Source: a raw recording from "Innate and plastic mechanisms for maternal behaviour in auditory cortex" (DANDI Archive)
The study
Mouse pups away from the nest emit ultrasonic distress calls, and virgin females can learn to retrieve them while co-housed with a mother and litter. The authors imaged calcium in excitatory or inhibitory neurons of female auditory cortex during tones, pup calls and altered calls, to ask how much of the sensitivity to pup calls is innate and how experience and oxytocin shape it.

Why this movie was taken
It is one of many recordings made at stages of co-housing. Mouse NV43 (C57BL/6), a virgin still classed as naive, was imaged in vivo 24 h before her first pup retrieval. Pitch-shifted versions of a pup call were played; the session name suggests call 61f shifted by 3, 6 and 9 semitones. Sound times are not stored, so no change can be tied to a sound. Two-photon imaging, one grey panel: a calcium indicator (type not recorded) in excitatory neurons, brighter when calcium rises with firing. Excerpt of raw frames 501-734 of 980, about 0.26 s apart, 59 s in all; 3-frame running mean, light smoothing, fixed contrast, gamma 0.7. Motion and bleaching are not corrected; scale and orientation are unknown.

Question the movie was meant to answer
Do excitatory neurons change in brightness while pitch-shifted pup calls are played, and if so which cells and when?

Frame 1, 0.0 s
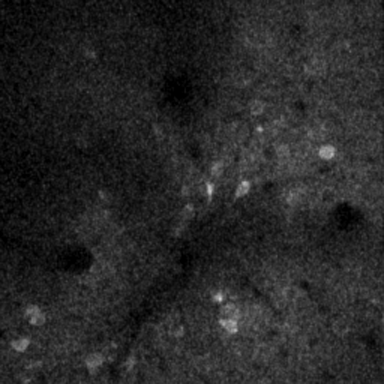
This is a patch of auditory cortex in a living virgin female, where excitatory neurons receive sound-driven input from the thalamus and from each other, while local inhibitory cells, unlabelled here, limit how many fire. When an excitatory neuron spikes, calcium enters through voltage-gated channels, binds the indicator and brightens the cell; as calcium is pumped out, the glow fades, usually over a second or so, much slower than the spikes themselves. The recording asks which of these neurons respond when a pup call is shifted in pitch, a day before this female first retrieves a pup.

At this moment only a small minority of neurons stand out: a round soma, two tapered cells in mid-field, a small cluster across the dark band from them and a few cells near one corner. Many others are faint, some as dim rings, as expected when indicator fills cytoplasm but not the nucleus. The haze between them is probably neuropil, the mixed dendrites and axons. The dark round gaps and diagonal band are probably blood vessels and their shadows, which also dim the tissue beneath. Sparse firing would fit this picture, but one frame cannot separate active cells from those with more indicator or higher resting calcium; the evenly filled round soma may be one of the latter.

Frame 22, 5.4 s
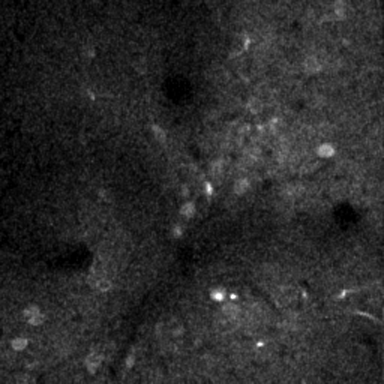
Different excitatory neurons took turns being active, as expected when inhibition and selective inputs keep firing sparse. Across the dark band, the lower cell of the cluster and the small spot above it faded within about two seconds, so at least part of their earlier glow was probably a decaying calcium transient. Meanwhile the right-hand tapered neuron brightened to a peak near 2.3 s, then dimmed to a faint soma by 5.4 s, probably after a short burst of spikes. Its left neighbour brightened only at the end. The round soma stayed bright, favouring high indicator or resting calcium.

From about 4 s the compact spot in the cluster lit up again. Half a second later a smaller spot beside it, another spot farther out and thin processes near the right edge brightened in step, and a branched process appeared near the top. The small spots and right-edge processes could be dendrites or axons of one neuron crossing the plane, or of cells sharing input. Almost nothing dimmed and the field barely moved, so activity is likelier than a focal shift. Without sound times, neither sequence can be called a call response.

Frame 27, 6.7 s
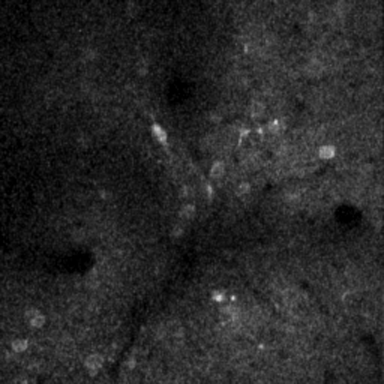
A group of neurons and fine processes above the dark band probably became active together. The elongated neuron beside the upper vessel shadow brightens over about half a second from 5.4 s, with a thin process at its upper end. Within a fraction of a second a short branched process, two spots above mid-field and the haze of neuropil around them brighten too. By 6.7 s the processes and neuropil are already dimming while the elongated soma is still near its peak, as expected if calcium clears faster from thin processes. Spikes travelling back into the dendrite would explain its share of the signal.

Many structures brighten and few dim, so shared excitatory input fits better than a change of depth. That is what a sound might evoke, but sound times are not stored. The tissue does slide slightly sideways toward 6.7 s, which may be why the round soma looks squarer and a mid-field soma resolves into a ring. The tapered cell that lit up by 5.4 s and the processes near the right edge and top fade, probably as their own transients decay.

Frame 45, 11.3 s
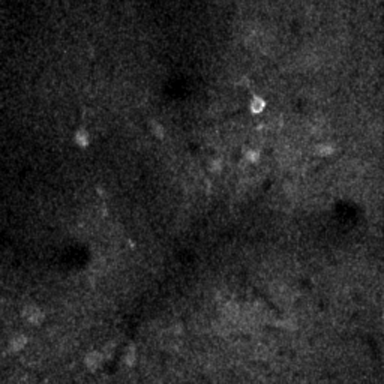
Three excitatory neurons probably fired in succession, each with its own calcium transient, so activity here is staggered as well as shared. The strongest case is the ring-shaped neuron in the upper field. It was already a faint ring for several seconds, then brightened sharply between 10.5 and 11.3 s along with a process, while its nucleus stayed dark. Spikes probably opened calcium channels in its soma and dendrite; a focus change alone would not easily explain so large a rise in a cell already visible.

Before it, a mid-field cell below brightened at 9.0 s, peaked near 9.7 s with a short process, and partly faded. A left-hand neuron then appeared by 10.5 s with a long, probably apical, dendrite, which dimmed as the soma did. The elongated neuron faded over about two seconds while nearby cells held their shape, favouring calcium clearance after firing. At 11.3 s the round soma and corner cells blur, so tissue motion still contributes.

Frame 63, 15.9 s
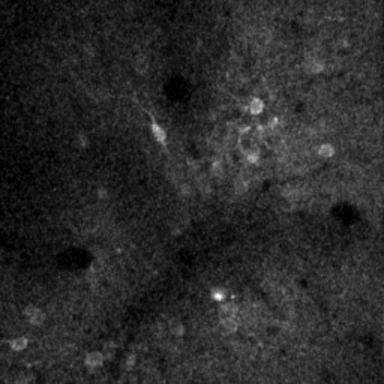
The ring-shaped neuron went through a large calcium transient, the clearest sign of firing so far. Its soma and dendrite brightened further to 12.0 s, probably through a burst of spikes, then the soma fell to about half by 14 s and under a third by 15.9 s, still well above its resting glow. The dendrite was dark again by about 13 s, perhaps because thin processes clear calcium faster, having more membrane for their volume. At its brightest the soma exceeds the display range, so its solid look need not mean calcium filled the nucleus.

As it decayed, the mid-field cell below brightened again by 12.8 s, and a neighbour peaked near 14.1 s and dimmed. By 14.3 s the compact pair across the dark band lit up with the same distant spot and right-edge processes as about 10 s earlier.

At 15.5-15.9 s the elongated neuron, its dendrite and the mid-field branched processes and neuropil brightened together, again about 10 s after their last joint rise. Little dimmed, so this is probably a repeated volley of shared input rather than a depth shift. A 10 s repeat would suit a sound schedule, but none is recorded.

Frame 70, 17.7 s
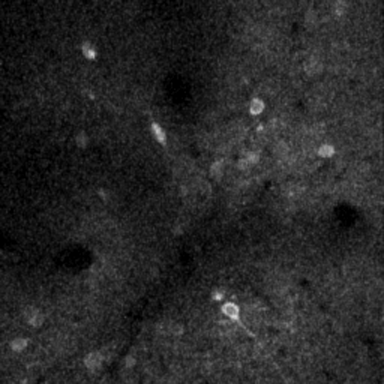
A neuron in the cluster across the dark band probably fired at the end of this interval. Its soma first resolved as a faint ring around a dark nucleus by 17.2 s, then brightened sharply between 17.4 and 17.7 s together with a tapering process, probably a dendrite. Nearby cells barely changed over that last step, favouring calcium entry from spikes, probably including spikes travelling back into the dendrite. Its compact neighbour was already dimming, so the two did not peak together.

Earlier, an upper-left neuron appeared at 16.4 s, was bright by 16.9 s and dimmed slightly by 17.7 s, suggesting another transient that began about a second after the shared volley. The elongated neuron's dendrite faded by 17.4 s while its soma stayed bright, and the mid-field curved and branched processes and neuropil faded over the same period. The field held still, so this order probably reflects faster calcium clearance in thin processes after one common event, not a change of depth.

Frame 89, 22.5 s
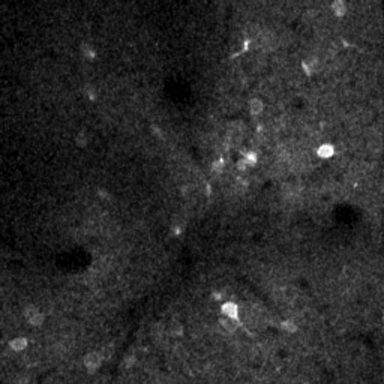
Two adjacent neurons in the cluster across the dark band probably fired in turn. The neuron that had just lit up stayed bright to 19.2 s, then dimmed by 20.0 s and its dendrite faded from view, while the neighbour directly below flared as a bright ring. The neighbour then faded to a faint outline as the first soma and its dendrite brightened again by 22.5 s, suggesting a second burst. A small tilt in depth could exaggerate this exchange, although the corner cells held their shape.

In mid-field, a neuron rose abruptly between 20.0 and 21.0 s with a short process, a pattern favouring spike-driven calcium entry, then partly dimmed. The soma toward the right edge instead climbed over several seconds, perhaps as repeated firing added calcium faster than it was cleared. The elongated neuron and the upper ring-shaped soma faded.

By 21.8-22.5 s, bright processes without clear somata appeared in the upper field, one of them where a branched process had lit near 4.6 s. Little else dimmed and the tissue held still, so calcium entry in neurons whose cell bodies lie outside the plane is likelier than a focal shift.

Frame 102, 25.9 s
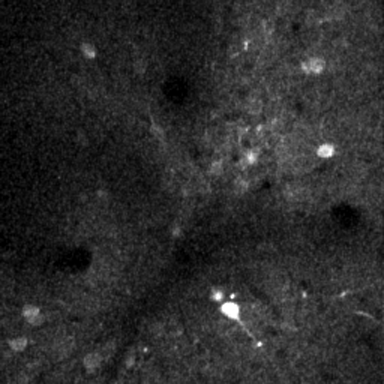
The tapered neuron in the cluster across the dark band probably fired a third burst. Its soma dimmed from 22.5 to 24.8 s and its dendrite dropped from view, as expected while calcium is cleared. The soma then brightened sharply by 25.3 s and exceeded the display range by 25.9 s, with the dendrite visible again, consistent with spikes travelling back into it. The bright spot along the dendrite is probably not its own: the same spot lit near 5 and 15 s, with the small spot beside the cluster and the right-edge processes, while this neuron was dim. It now lights with that set again, so a different neuron's process probably crosses here. The compact neighbour climbed earlier, from about 23.3 s, so it and the tapered soma still did not rise in step.

A mid-field neuron below the bright pair made its own transient, peaking as a ring near 23.6 s and fading by 25.3 s. A lower-left neuron brightened abruptly at 24.8 s, then dimmed.

At 25.9 s the mid-field spots, fine processes and neuropil brightened together, about 10 s after their last joint rise, and an upper-right soma rose with them. The upper ring did not dim; the neuropil around it brightened and hid it. A third shared volley is therefore the best reading.

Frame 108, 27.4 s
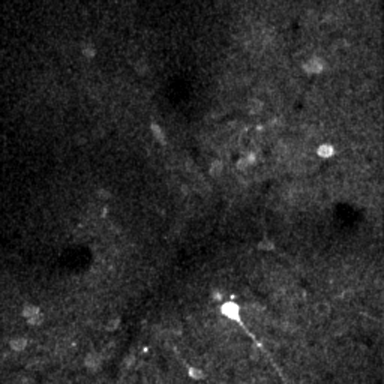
The tapered neuron across the dark band probably fired yet again, before calcium from its last burst had cleared. Its soma dimmed enough by 26.4-26.6 s to show a darker nucleus, then refilled past the display range by 26.9 s and stayed there, while its compact neighbour dimmed. By 27.4 s its dendrite can be followed well beyond the bright spot, probably lit by back-propagating spikes, while the spot itself starts to fade with the small spot beside the cluster, as a separate process would.

A neuron farther down the same side appeared at 26.6 s and brightened by 27.1 s with its own process, probably another transient.

The elongated neuron and its dendrite, the mid-field branched processes, a ring beside the upper vessel shadow and an upper-right soma all peaked near 26.1-26.6 s with the neuropil, then dimmed together. This is the third such event, again about 10 s after the last, and brightening far outweighed dimming on the way up. Shared, perhaps sound-driven, input with calcium clearance afterwards fits better than a reversing depth shift. As the neuropil faded, the upper ring became distinct again. A faint triangular soma emerged by the dark band, perhaps as a weak transient of its own.

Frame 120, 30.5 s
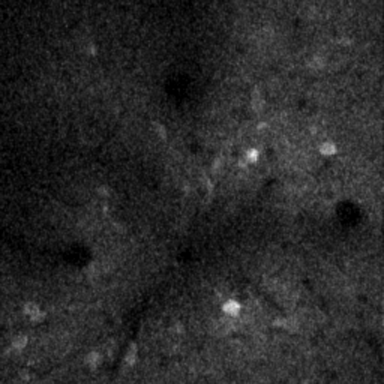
The tapered neuron across the dark band is probably clearing calcium after its run of bursts. Its dendrite was lost from the distal end inward, leaving a stub at 28.4 s and almost nothing by 28.9 s, while the soma stayed past the display range to about 28.9 s and then dimmed by 30.5 s. Faster clearance in thin dendrites fits that order, and the field was still steady then. The lower neuron with its process, the triangular soma and the small spots faded over about the same two seconds, probably as their own transients decayed. From about 29.7 s the tissue slid and blurred, so the last changes, including the rounder outline of the tapered soma, are less certain.

A branched process near the upper right corner peaked around 28.4 s, probably a dendrite briefly loaded with calcium. The left tapered cell beside the dark band brightened again near 28.9 s, now with a curved process rising from it, and then faded.

The right-hand cell of the mid-field bright pair brightened by 30.5 s while its partner did not. This may be firing, though it coincides with the movement.

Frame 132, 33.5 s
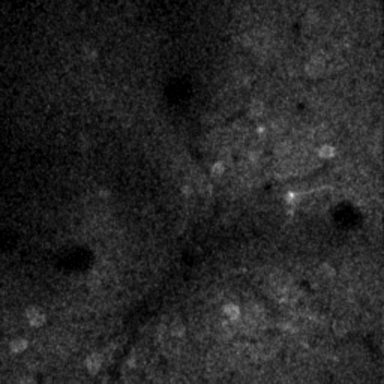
A branching dendrite probably brightened beside the right-hand vessel shadow, late in an interval when earlier transients were mostly being cleared. It began as a diffuse glow at 32.5 s, strengthened by 33.0 s and condensed by 33.5 s into a compact spot with a long thin process and a shorter one. The spot is smaller than nearby somata, so it is more likely a branch point of a dendrite whose cell body lies outside the plane. Back-propagating spikes or a local dendritic spike could load it with calcium, but sharpening from a blur also suggests it moved into focus.

The right-hand cell of the mid-field pair stayed bright to 31.0 s and dropped steeply by 31.5 s, perhaps partly by leaving focus. A neuron beside the tapered one flared at 31.0 s and faded by 32.0 s. It may have fired briefly, but the tissue was sliding and blurring at that moment and other small structures near it appeared too, so focus could have produced part of the flare. The tapered soma dimmed gradually throughout with no new burst, consistent with continued calcium clearance.

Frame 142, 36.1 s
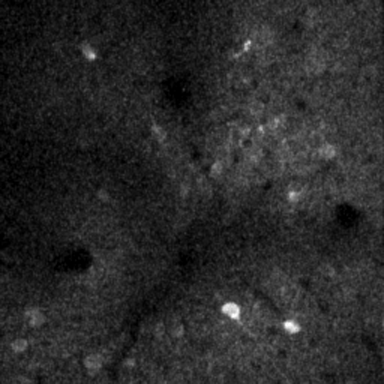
Two excitatory neurons across the dark band probably fired almost together, unlike the staggered pairs before. The tapered neuron was still a dim disc at 34.3 s, but by 34.8 s it was a bright ring and a compact neuron to its right had flared from almost nothing. The corner cells held their shape, favouring spike-driven calcium entry over a focal jump. Shared input could align them, but so could chance. A third, fainter cell nearby rose with them and faded by 35.6 s.

The tapered neuron's soma and dendrite peaked near 35.3 s, consistent with back-propagating spikes. The dendrite had nearly faded by 36.1 s while the soma stayed bright, again fitting faster clearance in thin processes. An upper-left neuron followed by 35.3 s, with a short process in the upper field.

The branching dendrite lost its long process by about 34.8 s but kept its bright spot. At 36.1 s the mid-field spots, neuropil and elongated neuron began to brighten together for the fourth time, again about 10 s after the last. With so steady a repeat and little dimming elsewhere, shared input, perhaps from a sound, is more likely than a depth shift.

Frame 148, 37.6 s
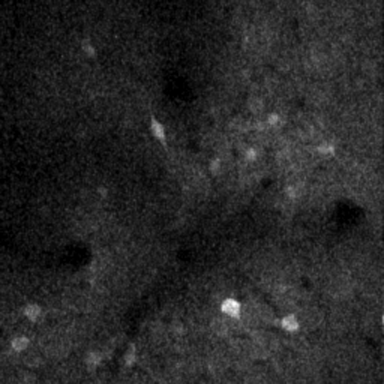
The fourth shared volley above the dark band peaked and decayed, and then the tissue moved. The elongated neuron rose over about half a second from 36.1 s and showed processes at both ends by 36.9 s, as back-propagating spikes could produce. The mid-field beaded, branched process and the neuropil peaked with it near 36.6 s, before any movement, so these rises are probably calcium entry through shared input.

From about 37.4 s the field slid and blurred. Over those frames the branched process dissolved, two compact somata took shape around it, and the soma toward the right edge became irregular with a side process. That exchange of processes for cell bodies is probably a change of depth added to calcium clearance.

The tapered neuron's dendrite showed again at 36.9-37.4 s and was almost gone by 37.6 s, while its soma stayed bright. A further small burst is possible, but the abrupt loss coincides with the movement and says little about clearance. The upper-left neuron dimmed gradually, consistent with calcium clearance.

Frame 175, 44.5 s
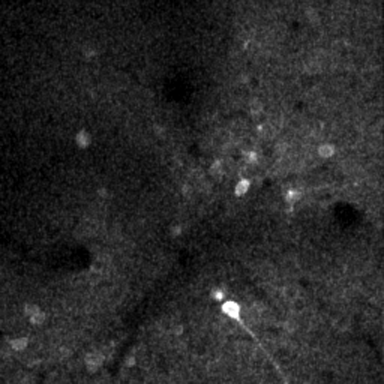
The tapered neuron across the dark band probably fired two more bursts. Its soma dimmed slightly by 38.9 s, exceeded the display range with a short length of dendrite at 39.9 s, faded over more than three seconds as calcium was cleared, then refilled between 43.5 and 44.5 s as its dendrite lit over a long stretch. The compact neighbour on the soma's opposite side now rose and fell with it both times. It had brightened on its own near 5 and 15 s, so it is probably a separate cell that now shares input with the tapered neuron.

A left-hand neuron flared at 38.9 s and again at 42.2 s with a thin ascending dendrite, fading in between, consistent with two transients outside those bursts. A mid-field neuron appeared as a ring at 43.5 s and stayed bright.

The branching dendrite brightened again at 44.5 s in the same place, while the field was steady, making repeated calcium entry more plausible than a chance change of focus. Brief tissue movements near 38 and 41.5 s make small changes at those moments less certain. The elongated neuron and the tapered cell's right-hand neighbour faded early.

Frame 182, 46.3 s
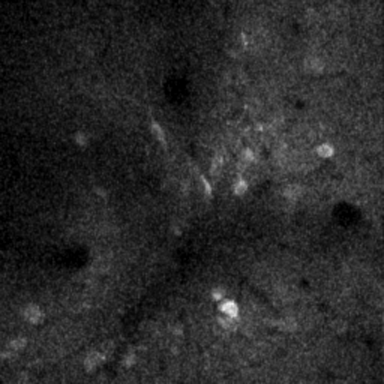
The imaged layer of cortex moved between 45.1 and 46.1 s, interrupting the view of the tapered neuron's latest transient. Its soma exceeded the display range and its dendrite stayed visible to 45.1 s; by 45.6 s the dendrite was gone, the soma was dimmer, and its neighbour below soon showed as a faint outline. Calcium clearance surely contributes, but over the same step the mid-field ring-shaped neuron dimmed and the branching dendrite spread into haze, which points to focus. A curved process also appeared where the left tapered cell lies, so it is probably part of that cell, seen at a slightly different depth or brightening itself.

The elongated neuron then brightened to 46.3 s with a process at its upper end. Movement overlaps its start, but the rise falls about 10 s after its last one, as in the four earlier events. Firing to a recurring input is therefore more likely than focus alone.

Before the shift, a short branched process in the upper field brightened by 44.8-45.1 s, a good candidate for local calcium entry or for spikes reaching a dendrite whose soma lies outside the plane.

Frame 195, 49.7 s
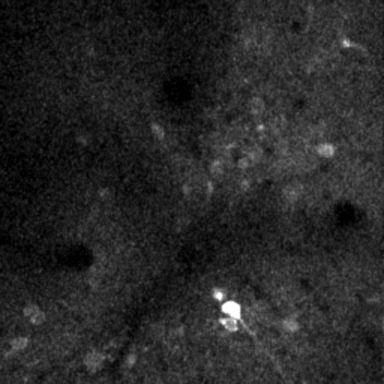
The tapered neuron across the dark band probably fired another burst, after its neighbour directly below had made its own transient. The tapered soma dimmed to about 48.1 s, then exceeded the display range from 49.2 s as its dendrite lengthened, consistent with back-propagating spikes. The compact neighbour opposite fell and rose with it yet again, so the two probably share input at present.

The neighbour below flared with short processes by 47.4 s, as the tapered soma approached its low point, then faded. It returned as a bright ring at 49.7 s with the tapered neuron still bright, so the two do not strictly alternate, which argues against simple mutual suppression.

A neuron to their right rose from 47 s, peaked at 48.6 s and dimmed, fitting one brief transient. The elongated neuron, its dendrite and the mid-field branched process reached their shared peak near 46.8 s, the fifth such peak at about 10 s spacing and a weak one in the neuropil. The dendrite faded first and the soma over almost three seconds, as calcium clearance would produce; the field was steady by then. A process near the upper right corner brightened by 49.2 s, where one had lit near 28 s.

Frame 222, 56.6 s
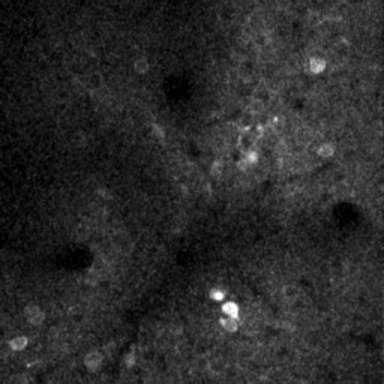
The tapered neuron across the dark band probably fired again. Its soma dimmed until 52.7 s, then exceeded the display range by 53.3 s with a long dendrite, as spikes travelling back into it would produce. The dendrite shortened by 55.3 s and was gone at 56.6 s as the soma dimmed. The compact neighbour opposite rose with it but stayed bright and peaked again near 55.8 s, so it is more likely a separate small soma sharing some input than a process of the same cell.

While the tapered neuron was dimming, the cell beside the band's lower end flared first, peaking near 51.5 s, and another below the cluster followed at 52.0 s; both were fading by 53.3 s. A short process near the lower-left corner peaked later still, near 52.7-53 s, so these were a sequence, not one volley. The lower neighbour faded by about 52.7 s and flared again near 56.3 s.

At 56.3-56.6 s an upper-right soma, an upper-left ring, the neuropil, the mid-field beaded processes and the elongated neuron started to brighten together. This comes about 10 s after their last joint rise, the sixth time in a row, with little dimming elsewhere. Shared input, perhaps from a sound, is likelier than a depth shift.

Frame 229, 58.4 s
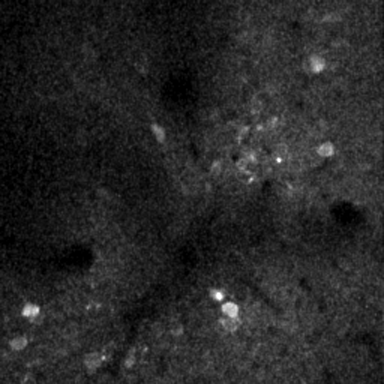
The sixth shared volley above the dark band was the strongest. The elongated neuron brightened to 57.1-57.3 s and showed a long thin process, probably a dendrite, running from its upper end past the vessel shadow. The mid-field branched process, the ring beside the vessel and an upper-right soma peaked almost in step, and the upper neuropil rose about 40 percent above its previous level. The elongated neuron's process was nearly lost by 57.9 s while its soma persisted. Spikes travelling back into the dendrite, followed by faster dendritic clearance, fit this well: the field was steady, and on the way up far more brightened than dimmed. The upper-right soma had flared this strongly only once before, near 26 s, so its drive varies from one event to the next.

The spread now reached the lower left. One corner cell peaked at 57.1 s and dimmed, and its neighbour above brightened strongly to 57.9 s, as a compact spot and short processes appeared in lower mid-field. These may be followers of the volley or separate transients.

The tapered neuron dimmed without its dendrite returning, so it took no obvious part.

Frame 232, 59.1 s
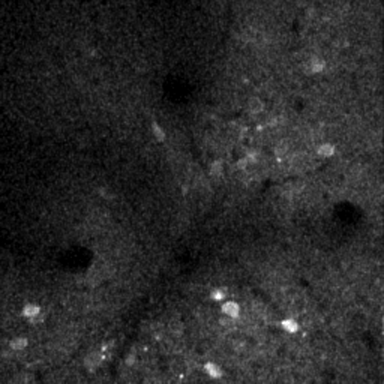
Two excitatory neurons across the dark band, one to the right of the tapered neuron and one below it, probably began firing almost together. Neither stood out at 58.6 s; both were visible somata by 58.9 s and much brighter at 59.1 s, the right-hand one with a faint process toward the tapered cell. Both had flared before, the lower one near 52.0 s and the right-hand one several times, so these are known active cells. Such a paired rise fits shared excitatory input, as suspected for other pairs here, but a few spots around the lower field brightened too.

The field was steady, and the tapered neuron and its compact neighbour kept their outlines, which favours calcium entry for the new pair. Above the dark band the mid-field beaded processes, a bright spot among them and the upper-right soma kept dimming, as expected while calcium from the last volley is cleared, and the upper ring became distinct as the neuropil around it faded. Frame averaging blurs the exact onset of the new pair, and the excerpt ends before any decay could confirm transients. The tapered neuron itself kept dimming slightly, with no new burst.

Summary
In this patch of auditory cortex, spikes let calcium into excitatory neurons and brighten the indicator, and clearance dims it over seconds. Known inhibition, unlabelled here, would help keep firing sparse, and only a small, changing minority of cells was bright at any moment.

The most regular event was a shared rise above the dark band. The elongated neuron with its dendrite, a mid-field branched process, a ring beside the upper vessel and the surrounding neuropil brightened together at about 5.6, 15.7, 26, 36.2, 46.5 and 56.8 s, every 10.1-10.3 s. At these moments many places brightened and few dimmed, so shared input explains them better than focus, although movement overlaps the start of the fifth. The largest single transient belonged to the upper ring-shaped neuron, which rose from 10.5 s, peaked near 12.0 s and settled by about 23 s. From 17.7 s the tapered neuron across the dark band dominated, probably firing repeated bursts (around 17.7, 22, 25, 27, 35, 39, 44, 49 and 53 s), most with dendritic calcium. Other cells flared more briefly, and two neighbours brightened together at 58.9-59.1 s without a recorded decay.

The tissue also moved, near 7-9, 11.5, 30.7, 38, 41.5 and 46 s. Changes of shape at those moments are the least certain.

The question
The movie answers this partly. Excitatory neurons did change brightness during the recording: the elongated neuron (six times, near 6, 16, 26, 36, 47 and 57 s), the upper ring-shaped neuron (from 10.5 s), the tapered neuron (repeatedly, 17.7-55 s), its right-hand neighbour (34.8 s), and the final pair (58.9-59.1 s, provisional).

The elongated neuron and its companions are the best candidates for a sound response. Their spacing is almost constant, and in three of five other recordings of this dataset, two of them from this mouse, background neuropil also rose every 10.2 s at the same frame counts. That suggests a common stimulus schedule, but the schedule is inferred, not recorded. The six rises differed in size, from about 6 to 41 percent in the upper neuropil, and an upper-right soma flared strongly only near 26 and 57 s. Pitch shift could cause this, but so could trial-to-trial variability: repeats of one sound activate differing ensembles in auditory cortex (PMC12685297). Which call was played, and whether any cell preferred one shift, cannot be answered. One naive session says nothing about experience or oxytocin.

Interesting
1. The tapered neuron's later bursts, near 35, 39, 44, 49 and 53 s, were 4.2-4.8 s apart and slid steadily through the 10.2 s cycle of the elongated neuron. A slow intrinsic or network rhythm is therefore more likely than regular sound. Confidence is low to moderate, since there are few bursts and earlier ones were irregular. The stimulus log and a silent recording would test it.

2. The tapered neuron and its compact neighbour are probably two cells with intermittently shared input: the neighbour rose alone near 4 and 14 s, the two rose together around 39-53 s, and they diverged by 56 s. A bright spot on the tapered cell's dendrite is probably another neuron's process, because it lit near 5, 15 and 26 s with a small spot and processes elsewhere. Confidence is moderate. A structural z-stack and paired trial-by-trial correlations would test both.

3. The elongated neuron's dendrite lost half its signal in about 0.5-0.8 s at each repeat, while its soma usually took 1-2 s. The ring-shaped neuron's dendrite was dark by 13 s, well before its soma. Thin dendrites are known to have faster calcium kinetics (PMC12929537). Confidence is moderate. Fast volumetric imaging with a calcium-insensitive label would separate clearance from drift.

